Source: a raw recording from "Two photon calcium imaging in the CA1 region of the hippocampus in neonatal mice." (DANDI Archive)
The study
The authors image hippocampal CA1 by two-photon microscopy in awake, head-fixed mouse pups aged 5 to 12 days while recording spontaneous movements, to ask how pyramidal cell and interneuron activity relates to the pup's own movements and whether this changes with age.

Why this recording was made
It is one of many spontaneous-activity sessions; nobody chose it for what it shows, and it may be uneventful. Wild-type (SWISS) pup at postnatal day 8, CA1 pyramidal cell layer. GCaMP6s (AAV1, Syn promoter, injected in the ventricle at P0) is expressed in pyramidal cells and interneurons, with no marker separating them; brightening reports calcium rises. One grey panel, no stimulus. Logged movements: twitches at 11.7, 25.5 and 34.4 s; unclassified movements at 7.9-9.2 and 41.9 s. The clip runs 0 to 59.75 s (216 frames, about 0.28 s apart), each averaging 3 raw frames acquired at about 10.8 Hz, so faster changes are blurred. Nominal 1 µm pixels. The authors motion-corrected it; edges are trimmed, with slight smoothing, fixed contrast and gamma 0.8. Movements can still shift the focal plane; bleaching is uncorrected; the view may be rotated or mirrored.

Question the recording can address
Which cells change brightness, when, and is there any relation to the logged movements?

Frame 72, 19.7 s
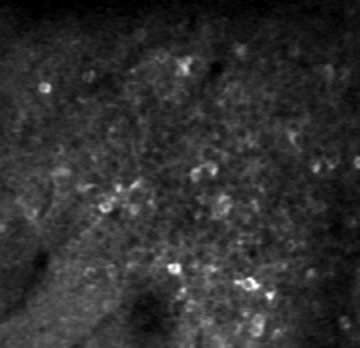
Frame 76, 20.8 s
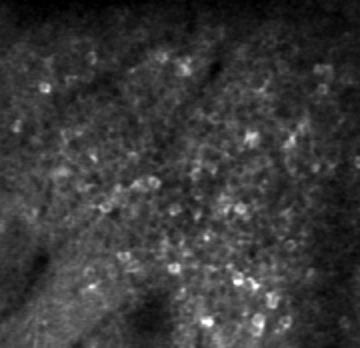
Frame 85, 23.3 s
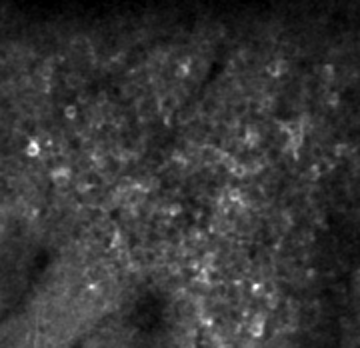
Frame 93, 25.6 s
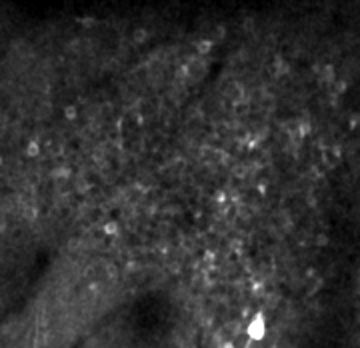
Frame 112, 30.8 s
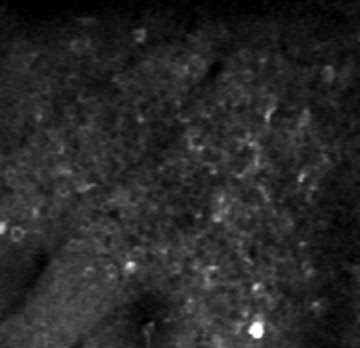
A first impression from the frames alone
The imaged plane may shift for many seconds, and the shift starts with the largest movement-free wave. Seen: the soma beside the small dark gap and the far-edge cell stay recognisable to about 17 s. The first changes shape at 19.7 s. Both are weak or unrecognisable in the 25.6-33.9 s frames and have regained much of their earlier form by 37.2 s. The small dark gap looks compact early, more like a thin diagonal slit at 22-34 s, and compact again at 37.2 s. The large soft soma also fades from about 25 s. The gap-side soma weakens again around 49.5-52.2 s and is back by 57.2 s. Inference: cells that lose and regain shape together, along with an unlabelled landmark, suggest a slow axial excursion and not only the brief shifts in the notes. If so, a posture or muscle-tone change missed by the movement log could accompany the 19-22 s and 48-55 s waves. That would weaken their label as movement-free and inflate the apparent recruits. Falling calcium in a few independent cells is the alternative for the somata, but it would not reshape the gap.

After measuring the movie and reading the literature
Cells dim separately; no lasting focus change found
In a one-minute recording of a baby mouse's hippocampus, 16 of 39 bright cells faded but only one of them came back on the schedule that a temporary change of focus would require, and the dark landmarks matched before, during and after, so the microscope's view probably did not sink or rise for many seconds.

The first reader saw bright cells and a dark gap lose and regain shape together and proposed that the plane moved axially for many seconds, starting with a population wave that has no logged movement. Deciding this properly needs a z-stack, a static marker or the raw shifts; none is available. What follows is inference from one channel.

The dimming is real but does not reverse together. Of 39 initially bright cells, 16 lose over a quarter of their brightness by 26-33 s, 10 gain and 13 are steady. One of the 16, the gap-side cell, regains half its loss by 37-42 s. The far-edge and soft cells do not return. The gap-side cell's change of shape at 19.7 s is a separate patch lighting up against it.

The gap is partly as described. Its area, elongation and dark core are steady. Yet its near tail is slightly darker at 19-33 s, and the outer contour's centre sits lower in 2 of 15 time bins. That part of the reader's 'slit' is seen; its cause is untested.

The main test compares quiet moments, with active pixels masked. Early frames match 30-33 s (0.896) as well as 40-42 s (0.888), 46-48 s (0.900) and 57-59 s (0.882), and 30-33 s is never the worst match at four other mask settings. An excursion that has reversed by 40 s requires it to be the lowest. The measure is sensitive: 10% foreign texture mixed into the real 30-33 s image lowers 0.896 to 0.863 and 20% to 0.787. A simulation puts a 2 um axial shift at 0.68-0.81, but that is a model.

One test went the other way. With brightness allowed for and the tested frames held out, 19-22 s matches the late template worse than all 14 comparison blocks, though it is ordinary against the early template. That is among the brightest periods, so newly active cells may explain it, but a brief or small shift inside the wave is not excluded. Early frames are also slightly less like later frames than later frames are like each other, which decaying calcium, bleaching or a micron-scale step could produce.

So a lasting, reversing focus change is not supported. Whether the 19-22 s wave is wholly free of motion stays open. Falling calcium is the likeliest cause of dimming, but neither it nor cell identity was tested, and bleaching may contribute.

The source paper, in the passages read, describes motion correction without an axial check. Axial artefacts in awake mice are well documented in PMC7318612, so the result is an ordinary control.

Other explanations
1) Axial excursion of 2 um or more lasting through 30-33 s and reversing by 37-40 s (about 2%): needs the quiet 30-33 s window to be the outlier and cells to return together; it is not, and 1 of 16 does.
2) Brief or small shift within the 19-28 s bright period (about 8%): for, the 14-of-14 outlier against the late template and the darker gap tail; against, no outlier vs the early template at 19-22, 22-25 or 25-28 s (-0.013, 0.020, 0.030).
3) Lasting step of about 1 um or less near 19-25 s (about 10%, may coexist with the main explanation): early-to-later matches are 0.882-0.900 and later-to-later 0.896-0.921; decaying transients would do the same.
4) Bleaching as a contributor (about 10%): 15 of 16 dimming cells do not recover by 37-42 s, which fits; but 10 of 39 brighten and 13 are steady.
5) Fixed display contrast around the gap: brighter neuropil emphasises the stripe, but the small tail change survives local scaling, so this is not the whole account.

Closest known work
PMC7318612 (opened by keyword) is nearest: axial motion in awake mice makes synapses brighten or dim with running, measured with vessels as an activity-independent marker and a reference volume. Same: the concern and the unlabelled landmark. Different: adult cortex, synapses, logged locomotion; it notes that ~10 um somata change little with a few microns. PMC9363116 (opened by keyword): same dataset, no such check in the passages read. PMC7438055 (not opened, abstract): dense synchronous developing CA1 makes transients hard to attribute. Nothing is left as new beyond a negative control for this clip.

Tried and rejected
Unmasked template correlation: falls at 19-37 s but follows brightness (r = -0.81). My first regression, which included the tested frames, gave 19-22 s a residual of +0.013; the held-out version (-0.013 early template, -0.071 late template) replaces it. Nuclear contrast varies with activity. Nuclear matching, early vs 30-33 s 65-69% and early vs 39-43 s 67-69%, agrees but also falls during waves (0.56-0.65). Tile shifts returned exactly zero, probably from the shared mask, and are not used. Largest single-frame dips (59.2-59.8 s) lie at the clip's end, where the comparison is one-sided; smaller dips occur at the logged 41.9 s movement and at 33.1 s. Other3 could not serve as an axial control.
Processing: averaging 3 raw frames hides sub-0.28 s jitter but cannot create or erase a many-second excursion. Fixed contrast, 8-bit depth and gamma were inverted, with 0.04% of pixels saturated. The authors' lateral correction would hide lateral, not axial, motion. A 60 s excerpt cannot show slower drift.

